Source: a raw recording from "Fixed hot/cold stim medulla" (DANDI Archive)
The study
The authors image live larval zebrafish by two-photon microscopy while the water flowing past is warmed and cooled, to ask how neurons of the medulla represent hot and cold. Optical planes through the hindbrain were recorded one after another, each with its own run of the same roughly 18 min sequence.

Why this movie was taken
It is one plane (index 5) of fish 88, 6 days old, nac -/-; Elavl3-H2B:GCaMP6s, aimed at the medulla; neighbouring regions may be included. The calcium indicator sits in neuronal nuclei: each small spot is a nucleus, brighter when its neuron is active. Single grey panel, 171 frames, 0-1068 s; each frame averages 15 raw frames (6.3 s), so faster changes are blurred. Pixel 0.893 µm. Approximate water temperature: 25 °C at start; cooling to 18.5 (26-77 s); stepped warming to 33.7 by 216 s; slow drift to 31.8; cooling to 18.3 (318-411 s), held; warming to 25 (498-541 s), held; warming to 32 (627-659 s), held; cooling to 25 (733-807 s), then 18 (867-923 s), held; warming to 29 (971-1007 s); cooling to 25 (1020-1050 s); warming to 30 at the end. Lightly smoothed, fixed contrast, gamma 0.75; no motion or bleaching correction, so focal drift may alter brightness. Orientation may be rotated or mirrored. Not selected for content; may be uneventful.

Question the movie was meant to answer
Does the fluorescence of nuclei in this plane change with water temperature, and if so, where and when?

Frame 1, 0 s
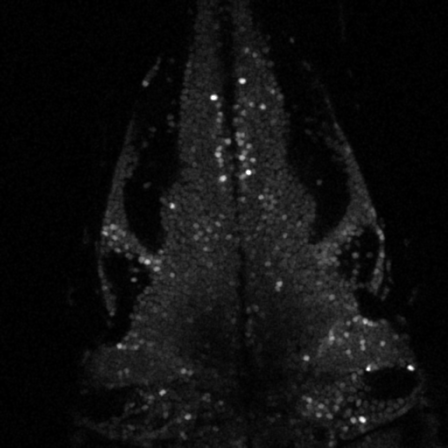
The system is the hindbrain of a 6-day-old zebrafish larva. If the taper shows orientation, the medulla narrows toward the spinal cord and broadens toward the front of the brain. Its two halves meet at a dark midline, and H2B anchors GCaMP6s in neuronal nuclei, so the packed spots are cell bodies while regions poor in nuclei, such as neuropil or fluid spaces, look dark. The curved lateral strips carry packed nuclei and the dark pockets beside them hold a few, so these are probably lateral bands of hindbrain neurons bordering neuropil. The broad front end may reach cerebellum or tectum; the differing pockets on the two sides suggest a tilted plane.

In other work on larval zebrafish, trigeminal and other somatosensory neurons carry skin temperature into the hindbrain, where circuits transform it and help adjust swimming. Warming and cooling will test whether neurons here report heat, cold or the change itself. Nuclear calcium rises and decays over seconds, so sustained activity should register better than single spikes.

At 25 °C, before the first cooling, most nuclei are dim, consistent with low nuclear calcium. Scattered brighter neurons include paired clusters flanking the midline of the caudal medulla and cells in the lateral and rostral tissue. They may be spontaneously active, or simply express more indicator; one frame cannot decide.

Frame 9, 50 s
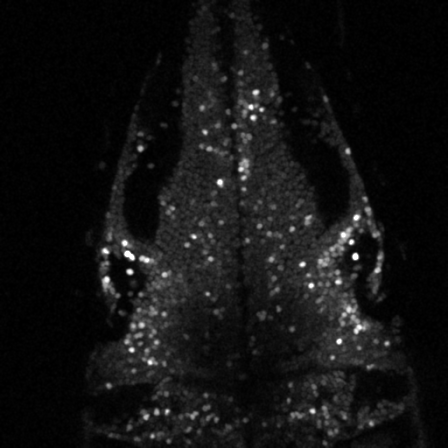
Cooling appears to recruit lateral hindbrain neurons on both sides. Nuclei along the lateral strips, inside the adjoining dark pockets and down the rostrolateral edges are a little brighter by 25 s, while the tissue is still settling, and brighten progressively once the water cools from about 26 s. Some cells lead by 31 s, and many more have joined by 44-50 s. Cold-excited skin afferents, perhaps trigeminal, probably drive these neurons, but one ramp cannot separate falling temperature from cold itself. A direct effect of cooling on the indicator should lift all nuclei alike, yet most medial nuclei stay dim and the bright caudal midline group hardly changes, so its activity is not obviously cold-driven.

The tissue settled to a somewhat different depth before cooling, so differences from the first frame, and the small early gain in the strips, partly reflect different cells.

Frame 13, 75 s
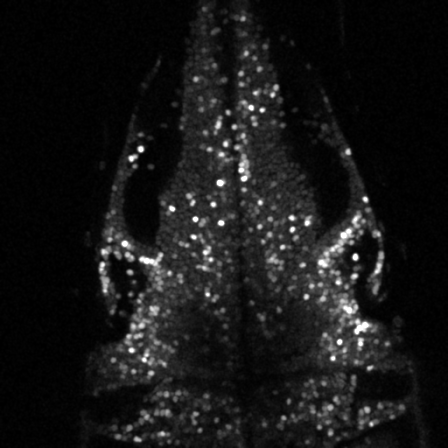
As the water nears 18.5 °C, the cold-associated response spreads from the lateral hindbrain into its medial and caudal parts. Medial neurons on both sides of the midline brighten by 57-63 s. By 69-75 s many more have joined down the narrowing medulla, including cells around the caudal midline group, and beyond the transverse gap at the rostral end. This weakens my earlier view that cooling largely spares the medial and caudal medulla. Tissue outlines hold steady and many neighbouring nuclei stay dim, so focal drift or a uniform indicator effect is unlikely.

The lateral strips remain strongly active, but a few early responders, such as neurons just medial to one strip and inside the opposite pocket, fade before cooling ends. These may adapt or follow cooling rate, whereas late cells probably have colder thresholds or integrate input slowly. Some may instead reflect swimming or arousal; the coming warming should help separate cold-driven cells from the rest.

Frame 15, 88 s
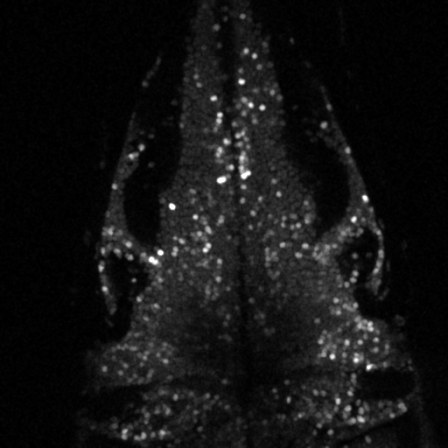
As cooling gives way to warming at about 77 s, the cold-associated activity collapses across much of the hindbrain, lateral regions first. Neurons in the lateral strips, dark pockets and one rostrolateral edge are already dimmer at 82 s, when medial neurons are still mixed, some gaining and some losing. By 88 s, near 21 °C, most lateral and medial cells have lost brightness and many are near background. Because nuclear calcium clears over seconds, their firing probably dropped close to the reversal. The water is still cooler than at the start, so many cells seem to need falling temperature or very low temperature, rather than coolness alone.

The fade is uneven: some lateral nuclei stay bright, including a few at the inner end of one strip, and moderate activity persists in one rostrolateral cluster. They may hold a slower cold signal. The caudal midline group also stays bright, which supports my first view that its core activity is not cold-driven. A few neighbours there and one lateral neuron brighten, possibly with warming. A slight tissue shift at the reversal makes single-cell gains uncertain, but hardly explains so broad a loss.

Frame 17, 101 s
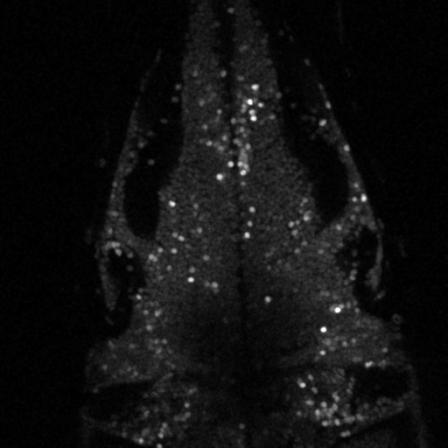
Warming now silences most of the remaining cold-associated activity and appears to recruit a sparser set of neurons. Nuclei in the lateral strips, medial medulla and rostrolateral clusters keep fading, including the bright cells at the inner end of one strip, so the slower cold signal I proposed for them is also decaying.

Against this decline, a short row of neurons beside the midline brightens at 94 s and persists at 101 s, as do two rostrolateral neurons on the same side. Other rostrolateral cells flare at 94 s, then dim. The persistent cells may respond to rising temperature rather than to heat, since the water is probably still below its starting 25 °C, but swim-related or spontaneous firing remains possible.

Tissue outlines shift by 101 s, so nuclei first seen then, such as those further rostral on either side of the midline, may simply have entered the plane. The caudal midline group also dims, weakening my claim that its activity is independent of cold, although the shift may contribute.

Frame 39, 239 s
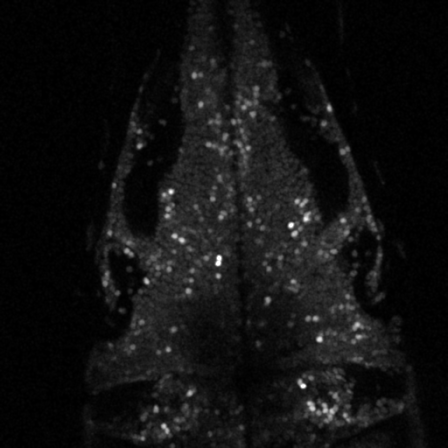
Strong heat appears to recruit bilateral groups of hindbrain neurons. Cells along both outer margins of the medulla, beside the dark cavities, respond little as the water first steps to about 30 °C near 160 s, then brighten on both sides by 214 s as it nears 33.7 °C. Many are still bright at 239 s, over 20 s after warming ended, so some probably signal heat itself, or respond slowly, rather than only rising temperature. More medial neurons also join late, including a vivid pair near the midline from about 226 s, along with cells in the lateral strips and rostral clusters.

The same margin neurons had flared at 132 s, with the water near 24 °C, in a burst that spread through the medial medulla and toward the spinal cord and had largely subsided by 144 s. So broad and brief an event suggests a swim or struggle. Heat is therefore not their only drive, and heat-driven swimming could contribute later.

The caudal midline groups are clear at 126 s and 188-195 s but weaker between and at 214-239 s. Their visibility follows repeated depth shifts, so it gives no secure temperature tuning. The midline row I proposed as warming-responsive at 101 s is gone by 126 s, so it was transient or left the plane.

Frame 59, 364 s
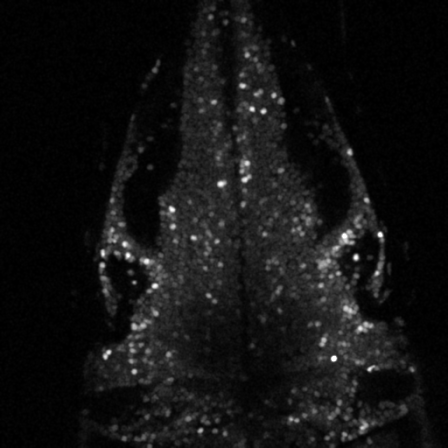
Cooling switches the hindbrain from its heat-associated population to its cold-associated one. The neurons along both outer margins of the medulla stay active from 239 to 302 s, long after warming stopped, supporting a sustained heat signal there. On top of this they flare at 264-276 and 320 s together with medial, strip and outer lateral cells on both sides, and fall back within one or two frames. Like the burst at 132 s, these flares probably accompany movement, so the one at 320 s need not be a response to cooling. The margins then dim on both sides by 346 s. The vivid pair near the midline is gone by 258 s, so its activity was probably transient.

The lateral strips, pocket cells and rostrolateral edges, recruited by the first cooling, begin to brighten on both sides around 352-358 s, near 26-27 °C, and are bright at 364 s. The water is then near 25 °C, where most nuclei were dim at the start, so coolness alone cannot explain this. Their delay of over 30 s after cooling begins suggests they need falling temperature within a permissive range, or integrate it slowly.

Caudal neurons change in both directions with no clear net gain, while a gradual depth change makes individual cells uncertain.

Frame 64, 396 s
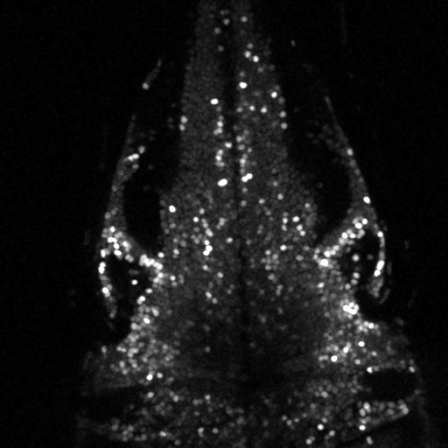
As cooling continues, the cold-associated response strengthens in the lateral hindbrain, then spreads medially and caudally, as in the first cooling. Neurons in both lateral strips brighten steadily, and both rostrolateral clusters fill with active cells by 377-383 s. Caudal neurons then form columns on either side of the midline, clear by 383-390 s, and medial medullary groups join most strongly by 390-396 s.

If the ramp is roughly linear, the medial cells join near 20-22 °C both times, although this ramp began much warmer and they took longer to respond. That favours an absolute temperature threshold over a fixed delay, probably combined with the need for continued cooling inferred at the first rewarming. The repeated order also makes chance swimming or arousal a weaker explanation.

A bright pocket neuron and one rostrolateral pair fade meanwhile, possibly adapting. The caudal columns now build bilaterally with stable outlines, so my first view of that region as not cold-driven looks wrong for many of its cells.

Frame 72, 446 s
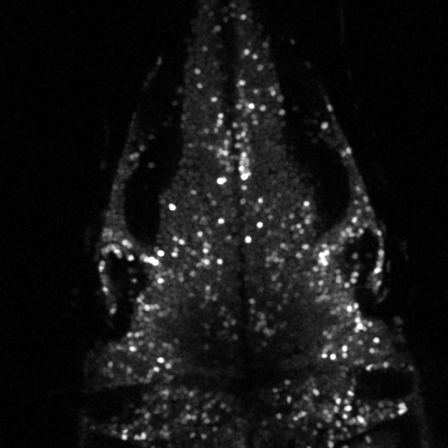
The cold-associated population peaks as cooling ends, then fades while the water stays near 18.3 °C. Medial medullary groups and the caudal midline columns fill in on both sides through 402-415 s, and activity is near its height at 408-421 s. The lateral strips and many medial neurons are already dimmer at 427 s, with the tissue outlines still matched, and fade further by 440-446 s. Constant cold therefore does not sustain most of this response. This supports dependence on falling temperature, although adaptation in skin afferents or hindbrain circuits could produce the same decay; in mammals, low-threshold cold afferents adapt rapidly once temperature is steady (PMC7025288). The fade is slower than after the first cooling: the strips lost about two thirds of their gain in the 13 s after that reversal, but only about a quarter in 13 s here. Rewarming therefore hastens the loss without being required for it.

A minority stays bright: neurons at the inner ends of both strips, one at the medullary margin and part of the caudal columns. They may carry a slower or sustained cold signal. Isolated bright neurons near the midline stand out at 440 s, but a depth shift then makes their recruitment uncertain and may exaggerate the later losses.

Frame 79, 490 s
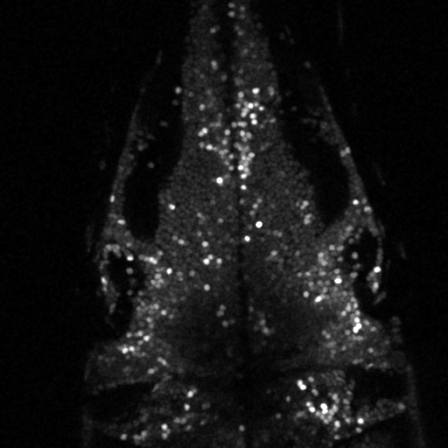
Constant cold lets the broad hindbrain response keep decaying, leaving a smaller set of active neurons. With the water held near 18.3 °C, many lateral-strip and medial medullary neurons dim gradually. The bright groups at the inner ends of both strips also fade by 477-490 s, so they look slowly adapting rather than truly sustained, as I had suggested. Falling afferent drive or adaptation within the hindbrain could explain this.

Two isolated neurons beside the midline stay bright throughout, as does a small group at one lateral hindbrain margin. They may encode steady cold, but tonic firing or high indicator expression would look the same.

The caudal columns remain active while their pattern changes: the brightest core dims and more caudal neurons stand out, especially on one side. Depth shifts between 459 and 477 s make that apparent recruitment uncertain, along with the rostrolateral losses and the new bright cells beyond the transverse gap. From 477 to 490 s the pattern is nearly stable, suggesting the fast phase of decay is over.

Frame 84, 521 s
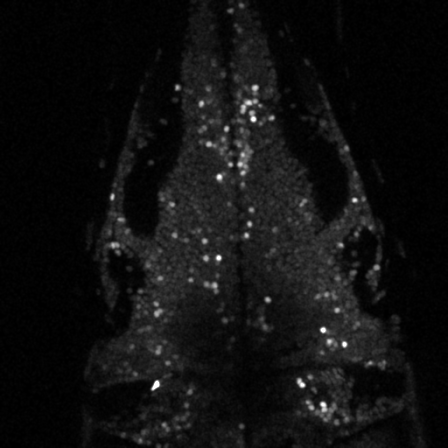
Rewarming shuts down much of the activity that remained in the cold hindbrain. Neurons in both lateral strips and rostrolateral edges are dimming slowly up to 496 s, drop faster from 503 s, just after warming starts, and many are near background by 515-521 s. Across the tissue the loss is several times faster than in the last seconds of constant cold, although no faster than the first fall after the cooling ramp ended. Some of the residual activity was therefore probably a steady cold signal that warming removed, including at the inner ends of the strips, which I had read as merely slowly adapting.

One of the two isolated midline neurons also dims sharply by 509 s, supporting cold tuning; the other stays visible but weakens. A few medial neurons remain bright, more like tonic firing or high expression, and the caudal columns fade more slowly and incompletely.

Meanwhile a few rostrolateral neurons and one rostral cell at the transverse gap brighten, the latter progressively from about 509 s. They may respond to warming, but a small tissue shift by 515 s makes new cells uncertain.

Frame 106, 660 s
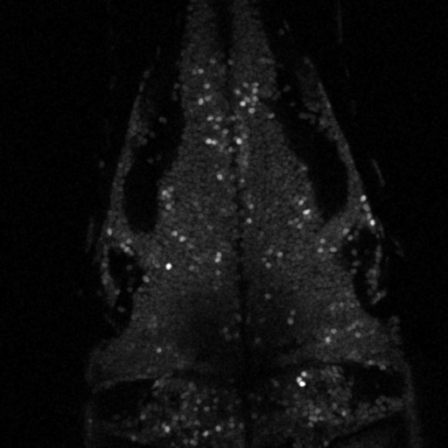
Warming below the hot range recruits the neurons along both outer margins of the medulla only weakly; their clearest activity here comes in brief bursts. A sparse row along both margins appears by 534-540 s and flares at 547 s with medial and strip neurons, just after the water reaches 25 °C. Most of the flare is gone by 553 s, and the remaining row fades through the constant-temperature hold. At 622 s, still near 25 °C, the margins, strips and outer lateral cells flare again on both sides and have largely subsided by 635 s. Such broad, short events suggest swims or arousal more than a temperature code. A depth shift between 521 and 547 s also exaggerates the first onset.

During the second warming itself the margins stay dim from 635 to 653 s, and only a few cells are brighter at 660 s, when the water is already near 32 °C. Rising temperature alone is thus a weak drive; these neurons may need heat for longer.

The caudal midline groups stay active through the hold and weaken by 660 s as the plane shifts, so heat need not be the cause. One vivid neuron medial to a lateral pocket is already visible by 616 s, before this warming, so heat did not start it. The rostral cell at the transverse gap is gone by 547 s, making its warming response doubtful.

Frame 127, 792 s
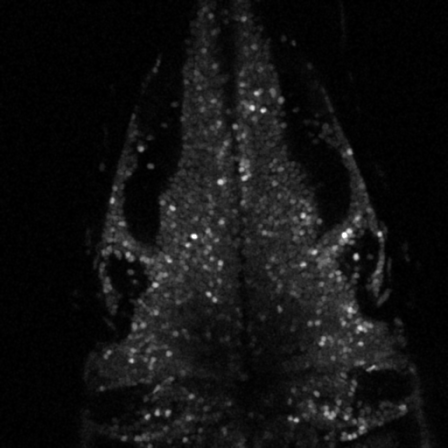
Sustained heat keeps neurons along both outer margins of the medulla moderately active, with brief bursts on top. The margins flare on both sides at 672 s, together with medial, strip and outer lateral neurons, and again at 722-729 s. Both flares fall back within two frames, so they probably accompany swimming or arousal. Between them the clusters remain brighter than in the 25 °C hold, even where the tissue depth matches, so heat itself, or slow integration of it, probably sustains them. They remain active early in cooling and dim gradually from about 766 s, without yet reaching their resting level at 792 s.

Neurons in the lateral strips and rostrolateral edges build up meanwhile, one strip from about 766 s, near 29 °C, and both sides by 792 s, near 26.7 °C. The lateral response can therefore begin above the original baseline, again about 30 s into a descent from 32 °C, which suggests that falling temperature and recent heat matter too. Medial neurons gain only slightly, in a small field-wide rise at 792 s. Gradual depth drift makes single cells uncertain, but not the bilateral trend.

Caudal midline neurons stay active through much of the hot hold, so heat does not simply silence them.

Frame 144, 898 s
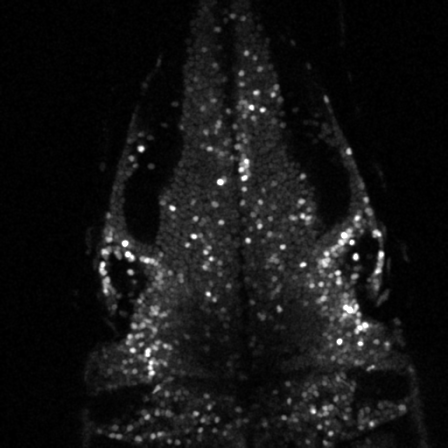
Pausing the cooling lets the hindbrain's cold-associated response lapse, and resuming it brings the response back more strongly. The water reaches 25 °C at about 807 s, then drifts only slowly. Neurons of the lateral strips and rostrolateral edges hold their activity until about 823 s, then fade between 829 and 861 s; the outer margins also settle to their resting level by about 836 s. A neuron inside one lateral pocket shows the full cycle: it fades during the hold, then is vivid by 880 s, about 13 s into the new cooling.

Lateral cells on both sides lead at 880 s, near 23 °C. At 886 s a small burst lifts medial and margin neurons on both sides, then partly subsides, so it may be movement-related. Medial groups and the caudal midline columns are only beginning to fill in by 898 s, near 21 °C. This supports falling temperature as the trigger, with colder water recruiting more cells; the somewhat steeper second ramp could also contribute.

One bright neuron beside the midline and a caudal pair persist through the 25 °C hold, so their firing is not specific to cold. Depth drift before 861 s makes rostral changes beyond the transverse gap uncertain.

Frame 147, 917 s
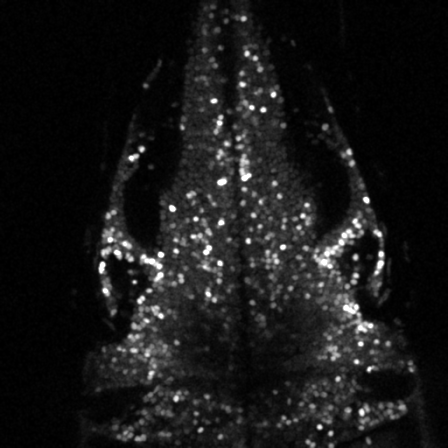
The cold-associated response moves from its lateral phase into broad recruitment of the medial and caudal medulla. The lateral strips and rostrolateral clusters are already strongly active, while medial neurons on both sides brighten modestly by 905 s, then more at 911 and 917 s. Caudal neurons on the previously quieter side of the midline join mainly at 911-917 s, making the columns more bilateral. Much of this filling-in comes near 19 °C, which fits later cells having colder thresholds, or integrating lateral or afferent input slowly.

Meanwhile, a neuron just medial to one strip and the vivid cell in the neighbouring pocket dim while cooling continues, so some early responders probably adapt, as in the first cooling. Changed nuclei beyond the transverse gap suggest a small depth shift, leaving those cells and single-cell losses uncertain, but the graded medial gain within steady outlines is hard to explain that way.

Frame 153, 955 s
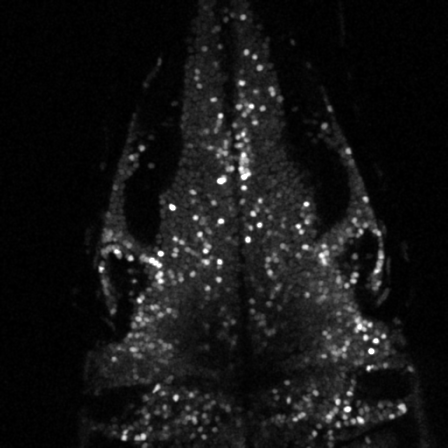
The hindbrain's cold response peaks as cooling ends at about 923 s, then decays while the water stays near 18 °C. Activity is highest around 924 s. Lateral-strip and rostrolateral neurons weaken by 930-936 s, and many medial neurons fade more gradually through 955 s. This repeats the loss seen in the earlier 18 °C hold, strengthening the case that most of these neurons need falling temperature, or adapt when cold becomes constant. Swimming or arousal is a less likely explanation for the same timing twice.

As before, a minority outlasts the ramp: neurons at the inner ends of both strips, more clearly on one side, several isolated medial cells and the caudal midline columns. The columns' brightest core hardly changes, so it probably carries slower or tonic activity that the ramp only modulates.

A few rostrolateral neurons on one side stand out more by 955 s. The tissue depth is nearly unchanged at 930-936 s but drifts slowly through the hold, changing which nuclei are visible there and beyond the transverse gap, so their apparent recruitment is uncertain.

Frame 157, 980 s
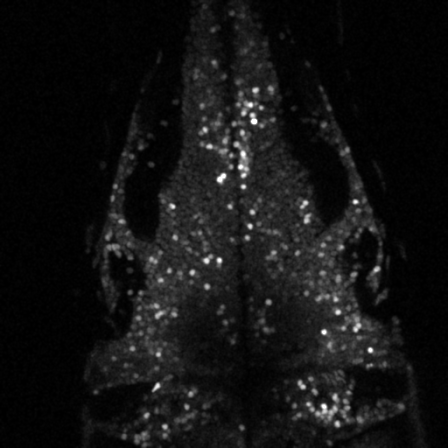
Early rewarming hastens the loss of the cold-associated activity left over from the ramp. Lateral-strip neurons keep dimming steadily from 955 to 980 s, at much the same rate before and after warming starts at about 971 s, so their decline here mainly continues the decay in constant cold. Rostrolateral and medial neurons, and cells beyond the transverse gap, hold up better to 967 s, then lose activity faster by 974-980 s. The water is still near 19 °C at 980 s, so in these cells rising temperature itself may withdraw their drive, as in the two earlier rewarmings.

The caudal midline columns largely persist, fitting slower or tonic activity. The most caudal neurons fade, while a compact group on one side of the midline stands out more by 974-980 s. One rostrolateral neuron brightens steadily from 967 to 980 s, possibly with warming. The outer medullary margins show no clear bilateral onset yet. The strong cluster beyond the transverse gap appears as the tissue texture there changes, so its recruitment is doubtful.

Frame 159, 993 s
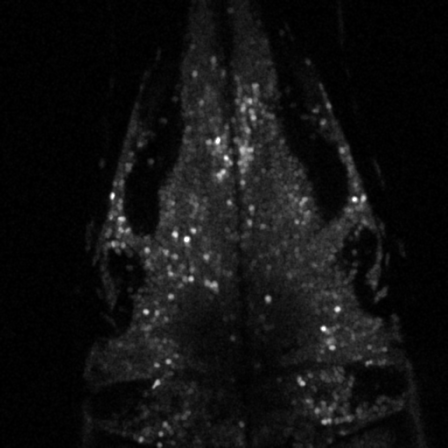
Rewarming keeps withdrawing cold-associated activity while a sparse set of neurons becomes active, probably driven by rising temperature. By 986 s, rostrolateral neurons and medial cells, especially on one side, are dimmer. By 993 s, with the water near 24 °C, many are near background, and the cluster beyond the transverse gap has faded too.

On one side, a small group of neurons medial to the strip is emerging at 986 s and brighter at 993 s. A few cells in both lateral strips brighten in parallel, suggesting that strips dominated by cold-responsive neurons also contain warming-responsive ones. Swim-related firing could contribute.

The caudal midline columns dim, particularly their most caudal part on one side, so their persistence at 980 s may have been slow decay rather than tonic activity. However, the tissue shifts and blurs by 993 s, making those losses and individual gains uncertain. The outer medullary margins show only weak, diffuse brightening, together with the outer lateral cells, not yet their strong activity in heat.

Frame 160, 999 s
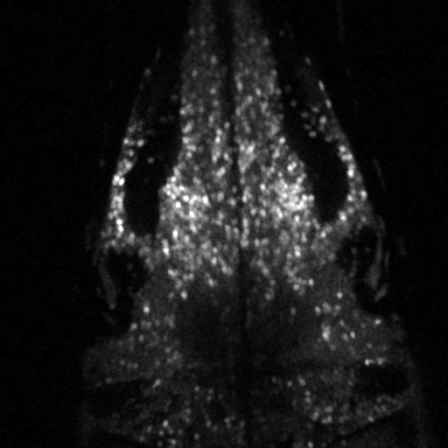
Most of the medulla brightens within one 6 s frame, in sharp contrast to the graded spread during cooling. Neurons at both outer margins gain most, forming dense bilateral clusters where heat also sustained activity, and their regional signal roughly doubles. Hundreds of others join medially, beside the midline, in the outer lateral tissue and toward the spinal cord, and the lateral strips gain more modestly. The rostrolateral tissue and the region beyond the transverse gap hardly change, arguing against a uniform optical or indicator effect.

The water has just reached 26 °C, so fast warming may have triggered the event, but the pattern resembles the briefer, weaker bursts at 132, 547 and 672 s, which came at very different temperatures. A swim or struggle, with motor and arousal circuits firing together, is therefore more likely than a pure temperature response. Many nuclei are smeared along the body axis and the plane is shifting, which fits movement but makes single-cell gains uncertain. Movement alone should not brighten so much tissue.

The bright group medial to one strip, which I linked to warming at 993 s, is no longer distinct, so its activity was transient or it left the plane. Whether the margins outlast the rest should help separate heat from movement.

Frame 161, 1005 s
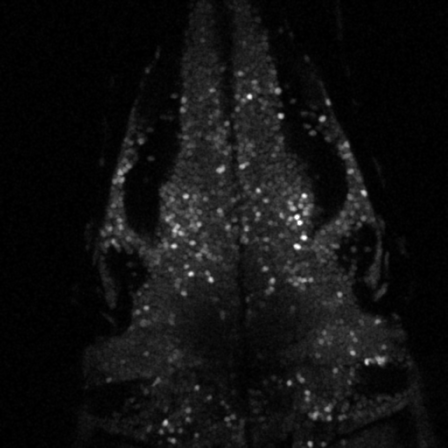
The burst across the medulla collapses within one frame although warming continues, so rising temperature alone did not sustain it. Medial and midline neurons lose most of their gain, caudal neurons fall below their level before the burst, and the lateral strips dim. Such brevity fits a swim or struggle: the earlier bursts also lost much of their signal in one frame, as expected when firing stops and nuclear calcium clears over seconds. Nuclei are now sharp where many were smeared, and the tissue has moved further, so a different depth probably exaggerates the loss.

Both outer medullary margins retain scattered active neurons, brightest on one side and still above their level before the burst, with the water near 28 °C. This supports a warming- or heat-related component there beneath the brief event, although slow calcium decay could contribute and even these clusters have thinned considerably. A pair of neurons flanking the midline and a short rostrolateral row on one side also stand out; they may be warming-responsive, but the plane change leaves their recruitment uncertain.

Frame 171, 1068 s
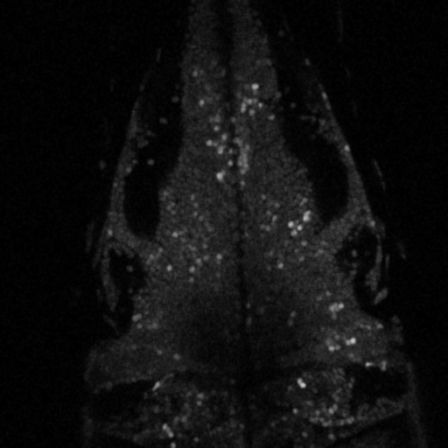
The lateral cold-associated population stays silent through the last cooling, while heat-associated neurons lose activity. As the water falls from 29 to 25 °C, the lateral strips, already dim at 1018 s, are no brighter by 1049 s than in the earlier 25 °C hold at a similar depth. Falling temperature is therefore not sufficient. The two descents from about 32 °C recruited these neurons only after some 30 s and several degrees of cooling, so this 30 s descent may simply be too short or too warm.

Both outer medullary margins keep bright neurons to about 1043 s, then thin to a few by 1055 s, fitting a fading heat signal. As the water rewarms to 30 °C by 1068 s they show no clear gain: a small cluster on one side was already bright at 1055 s, and a strong depth shift makes newly visible cells there and in the rostrolateral tissue uncertain.

The caudal midline groups are bright on both sides from 1018 to 1055 s, then weaken. Their appearance after 1005 s and their loss at the end both coincide with depth shifts, so neither can be securely tied to temperature.

